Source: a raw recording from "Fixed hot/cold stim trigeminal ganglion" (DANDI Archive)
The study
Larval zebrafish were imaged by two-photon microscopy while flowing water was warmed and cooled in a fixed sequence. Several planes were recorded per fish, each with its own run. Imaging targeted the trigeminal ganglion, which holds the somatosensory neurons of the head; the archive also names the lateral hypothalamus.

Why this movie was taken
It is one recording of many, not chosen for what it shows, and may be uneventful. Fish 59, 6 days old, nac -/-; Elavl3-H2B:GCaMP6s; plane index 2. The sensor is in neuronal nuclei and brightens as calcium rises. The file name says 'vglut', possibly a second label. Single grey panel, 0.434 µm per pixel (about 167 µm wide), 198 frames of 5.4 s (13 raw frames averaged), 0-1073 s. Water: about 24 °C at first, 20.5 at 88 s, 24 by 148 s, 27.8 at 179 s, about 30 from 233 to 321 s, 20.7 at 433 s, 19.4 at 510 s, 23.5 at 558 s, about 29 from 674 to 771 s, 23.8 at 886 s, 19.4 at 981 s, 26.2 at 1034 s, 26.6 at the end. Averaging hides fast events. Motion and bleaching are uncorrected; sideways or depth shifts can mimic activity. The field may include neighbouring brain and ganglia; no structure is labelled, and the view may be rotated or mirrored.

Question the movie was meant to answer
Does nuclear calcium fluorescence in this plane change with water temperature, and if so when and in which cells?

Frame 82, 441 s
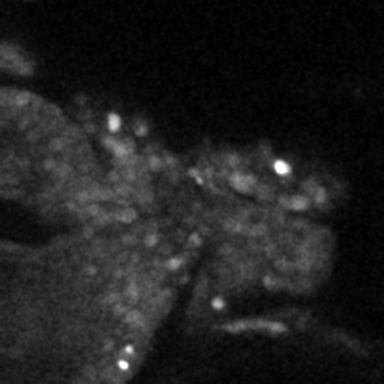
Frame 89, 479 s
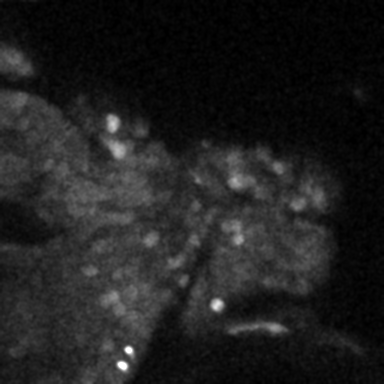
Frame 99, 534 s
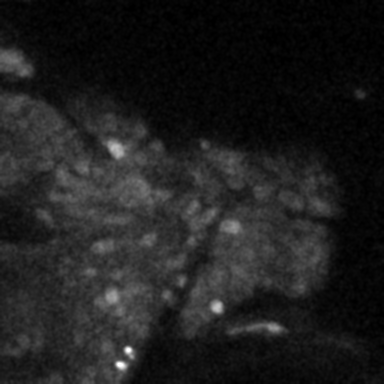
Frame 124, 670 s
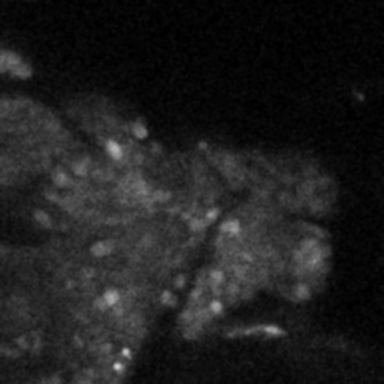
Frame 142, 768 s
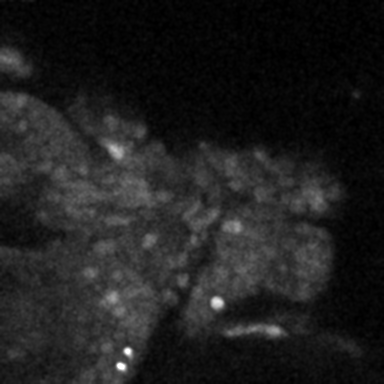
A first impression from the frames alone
One outer-edge site fires separate bursts at about 20.5, 26, 24.6 and 19.6 °C, all during cooling. Seen: flares at 441-458, 806, 855 and 980 s fall at the same place to within about 1 µm relative to the close-up frame; an adjoining, slightly offset nucleus accounts for the 349-376 s and 425 s activity. If this is one neuron, it bursts repeatedly across about 7 °C. That does not fit the notes' simple picture of cells taking turns at different fixed thresholds. Inference: it may be a cooling-gated burster, with temperature change setting burst probability and adaptation ending each burst, so that information lies in burst rate. The summary said repeat identity could not be confirmed; the positional match is the new element.

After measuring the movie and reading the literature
Ganglion spot flares repeatedly while water cools
One spot in a larval fish's head ganglion lit up at four or more different water temperatures during cooling, but the tissue also moved through the focus as the water cooled and fainter flares came at other times, so the movie cannot show that cooling triggers this cell.

The decisive test comes first. To say cooling triggers this cell one needs cooling and steady water at the same depth, and this movie does not offer it. The tissue moves through focus with the rate of temperature change (r 0.93-0.95 at a 22-32 s lag; 0.85 by another clipping). In the depth where the site shows best, 80 of 89 frames are cooling, so 8 of 8 onsets in cooling is chance (7.2 expected). Over the whole movie 9 of 12 onsets are in cooling, P = 0.07.

What is seen: 4 of 4 named flares, at about 20.5, 26.4, 24.6 and 19.5 °C, come from one site, to within about 0.7 µm, with matching footprints (r 0.93-0.95) distinct from two resolved neighbours. The 344 s flare at 28.7 °C also matches, correcting the reader, who assigned it to a neighbour. So one nucleus probably flares at different temperatures, with no single threshold.

What speaks against the cooling reading: a flare at 24-46 s in nearly steady water and weak ones at 561, 588, 648 and 729 s in warming or level water, 0.5-1.9 µm off and perhaps another cell. At the best-matched depth the site is active in 15 of 29 fast-cooling but 24 of 35 slow or flat frames, and it stays low through the steep cooling at 886-933 s. That does not favour a simple rate drive.

Other movies give modest support. Depth-stable plane 0 of this fish puts 0.82 of active frames in cooling against 0.46 of frames (P 0.061); 8 of 17 sites have separate episodes in one cooling and none in one warming, though several share a frame and may not be independent. Fish 60 is similar (4 of 9 and none; P 0.071). Plane 5 is the reverse (1 of 12 and 8 of 12), and plane 4 and fish 98 show episodes in both phases. The second cooling is stepwise, so an ordinary adapting cell could also give separate episodes.

Cooling-driven firing, bursts, adaptation and silence on warming are established in mouse cold thermoreceptors (PMC4591370; PMC7352406). Left as new would be the larval fish case with minute-scale episodes, not secured here. Trigeminal identity, adaptation, spike bursts and rate coding are untested; 5.4 s averaging hides spikes. No source paper was found. Volumetric imaging over repeated ramps, with depth-matched holds, would decide.

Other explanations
1. Depth gating: a cell that flares for any reason, in focus mainly during cooling (about 0.35). For: r 0.93-0.95 of depth with lagged dT/dt, 8 of 8 onsets where 7.2 are expected, resting signal falls in warming, dim flares outside cooling. Against: plane 0, which is depth-stable, still leans to cooling, though at P 0.061 and with resting signal also lower in warming at 3 of 4 inspected sites (0.144 to 0.112, 0.097 to 0.070, 0.154 to 0.129; the fourth 0.122 to 0.116).
2. Stacked nuclei with different thresholds (about 0.15; cannot be excluded from one plane). For: depth motion, 0.5-1.9 µm offsets of the early and warm-phase flares. Against: r 0.93-0.95 for the named four.
3. Stepwise stimulus: the second cooling has two fast segments (771-819, 886-933 s) and two slow ones, so a plain adapting cell could give separate episodes. Fits many plane 0 sites. Against at this site: flares at 848 and 978 s come in slow segments, and 886-933 s is nearly quiet.
4. Touch, flow or spontaneous firing: not testable here.
5. Focus flicker with no calcium change (below 0.03): smooth motion at onsets, fast rise and slower decay.

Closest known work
Nearest: PMC4591370 (opened in passages; model plus mouse corneal cold endings). Same: cooling raises firing, often in bursts; warming silences; firing adapts. Differs: mouse nerve terminals and spikes, not nuclear calcium in fish. What would be left as new is only the fish case and separate minute-scale episodes, and neither is secured here.
PMC7352406 (passages): mouse corneal cold thermoreceptors, ongoing activity raised by cooling, silenced by re-warming. Differs in species and readout.
PMC5492152 (passages): mouse skin cold fibres with dynamic and static responses; A-fibres often variable on repeated cold. Differs in tissue and range.
PMC5392520 (passages): several types of cooling-responsive mouse skin fibre; no slow episodes in the passages read.
PMC12151342 (part): larval zebrafish temperature behaviour; no ganglion match in what was read.
PMC5344906 (abstract only): bursting cold-receptor model.

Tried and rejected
Needed tests and outcome. Cooling versus steady at matched depth: not possible in this movie (9 non-cooling frames). Identity in three dimensions: tried in three planes, no clear match. Unselected cooling preference in a depth-stable plane: run, suggestive only (P 0.061). Repeated ramps: only two long coolings exist.
Rejected or limited: global shift as cause of onsets; Gaussian fitting to separate neighbours, which leaks; the first centroid run crashed and was redone. A check sites were picked after a check, so their bias is selected. Several neighbouring plane 0 sites peak in the same frame at 799 s, so the 8 sites there are probably not 8 independent cells. Fish 60 is not depth-stable (structure correlation down to 0.66, though not linked to dT/dt). Automatic flare counts differ between checks because the rules differ (e.g. 19 and 24 sites in the main movie).
Processing: 5.4 s averaging could merge short events into one flare and hides spikes; display saturation clips frames 82-85; smoothing can blend neighbours; none could place four flares at one site, but uncorrected depth motion could create the cooling preference.

